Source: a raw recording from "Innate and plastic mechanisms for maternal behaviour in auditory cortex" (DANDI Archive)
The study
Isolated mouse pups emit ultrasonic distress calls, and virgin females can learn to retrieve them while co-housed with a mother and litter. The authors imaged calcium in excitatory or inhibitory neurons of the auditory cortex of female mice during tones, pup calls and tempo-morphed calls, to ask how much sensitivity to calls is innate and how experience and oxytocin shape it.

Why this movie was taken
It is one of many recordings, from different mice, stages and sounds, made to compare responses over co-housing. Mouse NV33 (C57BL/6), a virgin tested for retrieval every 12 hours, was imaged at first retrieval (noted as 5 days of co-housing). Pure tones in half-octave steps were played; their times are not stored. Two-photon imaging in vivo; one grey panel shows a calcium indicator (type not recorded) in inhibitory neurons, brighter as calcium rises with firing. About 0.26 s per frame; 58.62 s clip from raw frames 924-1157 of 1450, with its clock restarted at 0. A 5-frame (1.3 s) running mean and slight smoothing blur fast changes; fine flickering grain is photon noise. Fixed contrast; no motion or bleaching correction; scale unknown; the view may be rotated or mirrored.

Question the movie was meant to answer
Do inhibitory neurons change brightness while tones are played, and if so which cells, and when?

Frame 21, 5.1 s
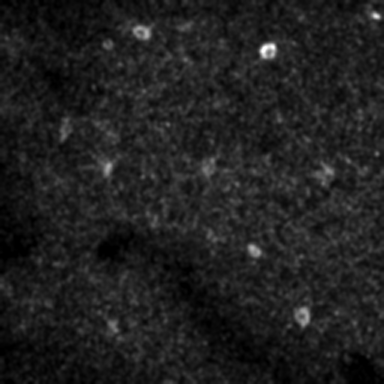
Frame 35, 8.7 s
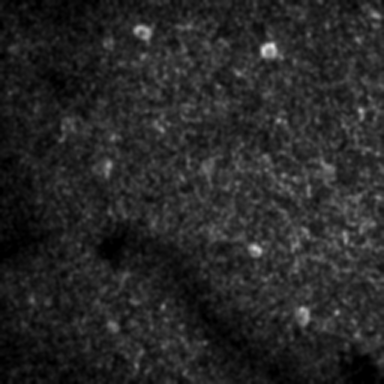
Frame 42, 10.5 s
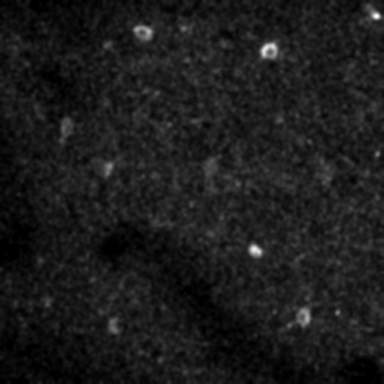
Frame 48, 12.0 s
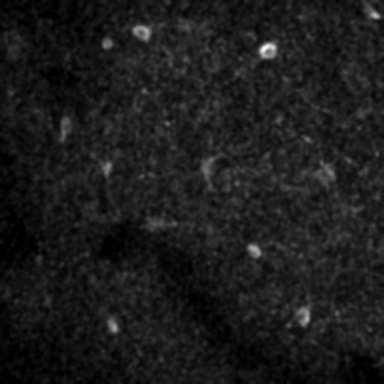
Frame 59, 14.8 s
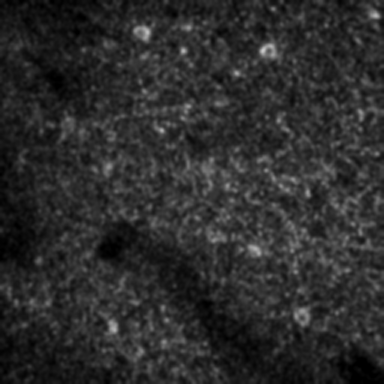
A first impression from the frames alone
Neuropil follows a 5.1 s clock with strong, weak and missing cycles. Frames: the mesh brightens strongly near 4, 9, 14, 35, 50 and 55 s, weakly near 19, 29.5, 40 and 45 s, and shows no clear episode near 24 s. The timing is regular but the size is graded. Inference: if one tone is played per cycle, the size sequence could be a population tuning readout carried by inhibitory dendrites and axons, with the 19-29.5 s run falling on non-preferred frequencies. Fluctuating arousal, or movement evoked by some tones, would also grade it.

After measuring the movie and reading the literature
Fibre mesh flashes on the sound clock
In mouse hearing cortex, the fine mesh between labelled inhibitory cells flashes on a fixed 20-frame clock that matches sound delivery, and the flash size tends to be similar when the same place in the sound sequence returns, clearly for pup calls and less firmly for tones.

Not testable here: size against actual tone frequency, because the order is not stored; a calcium-independent channel; face video; focal depth. So frequency tuning stays an inference.

What is seen is firm. The fine mesh between labelled inhibitory cells flashes strongly six times in a minute, by 43-65%, with weaker or no events on the other beats. Large peaks sit on one raw-frame grid, a multiple of 20 plus a few frames: 21 of 22 in four movies from three mice, and 8 of 10 smaller peaks in a second field. The tempo-morph movie is the exception, 1 of 4. Clips started at unrelated frames, so this is almost certainly sound delivery.

Does size follow the sound? For pup calls in this same field, yes: six calls are named in the record, and 5 of 5 pairs six slots apart agree (p=0.0001), two positions of six driving the mesh. For tones the evidence is fair. Nine tones repeated eight times would fill the recording; 6 of 8 pairs nine slots apart are closer than the median pair (p=0.028), and profiles of four movies agree without shifting (mean r=0.49, p=0.0015). Against it: the lag was picked after looking, only three pairs have both members large, one field does not repeat (0 of 2), and two of the mice agree poorly with each other (r=0.33, p=0.18).

The first reader's graded series needs correcting. Events at 19, 40 and 45 s are not weaker copies of the strong flashes: their maps are unrelated to those and contain somata, and the 45 s event starts before its beat.

Could processing have made this? The 5-frame running mean broadens flashes and blurs onset, and smoothing gives the mesh its grain, but neither creates a 20-frame grid or repeats nine slots apart. NV47 and NV25, averaged over 3 frames, show the same grid. Excerpting leaves 11-12 of 72 slots, which is why the repeat test is thin. Uncorrected focus shift is the serious artefact: cell patches lose likeness to their mean image during flashes (r=-0.93). Overlying mesh light would do this too; the data cannot separate them. Stray light, gain and lateral movement fit poorly.

No visible soma follows the mesh for tones (0 of 11). An apparent coupling for calls vanished on ring correction (0.71 to 0.02) and is withdrawn. Out-of-view labelled neurites are the likely source, with excitatory leak possible.

Tuned auditory neuropil is known (PMC7269667), and interneuron neuropil as a collective signal too (PMC6338468). The source paper was not readable. This is a modest new case of a known kind.

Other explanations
1. Arousal or locomotion as main cause of size: about 10% for tones, 3% for calls. It does not predict repeats by sequence position.
2. Sound-evoked movement or focus shift: about 12%. Could be sound-specific. Lateral shift is a weak predictor (r=0.25, 0.40, -0.10, -0.40 in four movies) and large shifts occur without flashes. Axial shift is not excluded: cell patches lose likeness during flashes.
3. Stray light or gain change: under 2%. Brightening scales with base brightness with near-zero offset, against a uniform added light; in strong flashes 18-64% of 11 somata fall, against gain.
4. Scattered light from visible somata: 3% here; mean soma change does not track the mesh (r=-0.07).
5. Leaky expression in excitatory neurites, in part or whole: about 30%; not testable here.
6. Adaptation producing strong and weak cycles: 5%; three strong flashes in a row argue against.

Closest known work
Nearest opened: PMC7269667 (passages), ferret and mouse auditory cortex: neuropil contamination changes cells' best frequency and can add apparent tonotopic order. Same: auditory neuropil carries frequency information. Differs: not restricted to inhibitory neurons; handled as contamination.
PMC6338468 (opened, passages), striatal cholinergic interneurons: cell-type-restricted neuropil as a collective readout of cells in and out of view. Differs: striatum, no sounds.
PMC8387235 (opened, one passage): same co-housing model; no neuropil imaging in the passage returned.
Abstract only: PMC5614559 (frequency-tuned thalamic axons); PMC6834370 (GABAergic cells of inferior colliculus).
Left as new: only that mesh in recordings labelled inhibitory is locked to sound and differs by sequence position in these movies. Nine searches did not find this, but the source paper was unread.

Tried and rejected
Stray light and gain, saturation, lateral motion. A position-specific mesh pattern was sought, not found: same-position map pairs (47/56 r=0.39-0.40, 48/57 r=0.37-0.38) are no more alike than 47/57 (0.41) and 48/56 (0.38). Soma patterns at lag 9: r=0.15, 0.11; at lag 6 in calls 0.72, 0.39, 0.27, 0.76, -0.75, uncorrected for mesh light. Withdrawn: sound-class-dependent mesh-soma coupling, and general soma suppression: raw changes are mixed, and the negative ring-corrected mean (r=-0.53, 0 of 11 below -0.6) may come from over-subtraction.

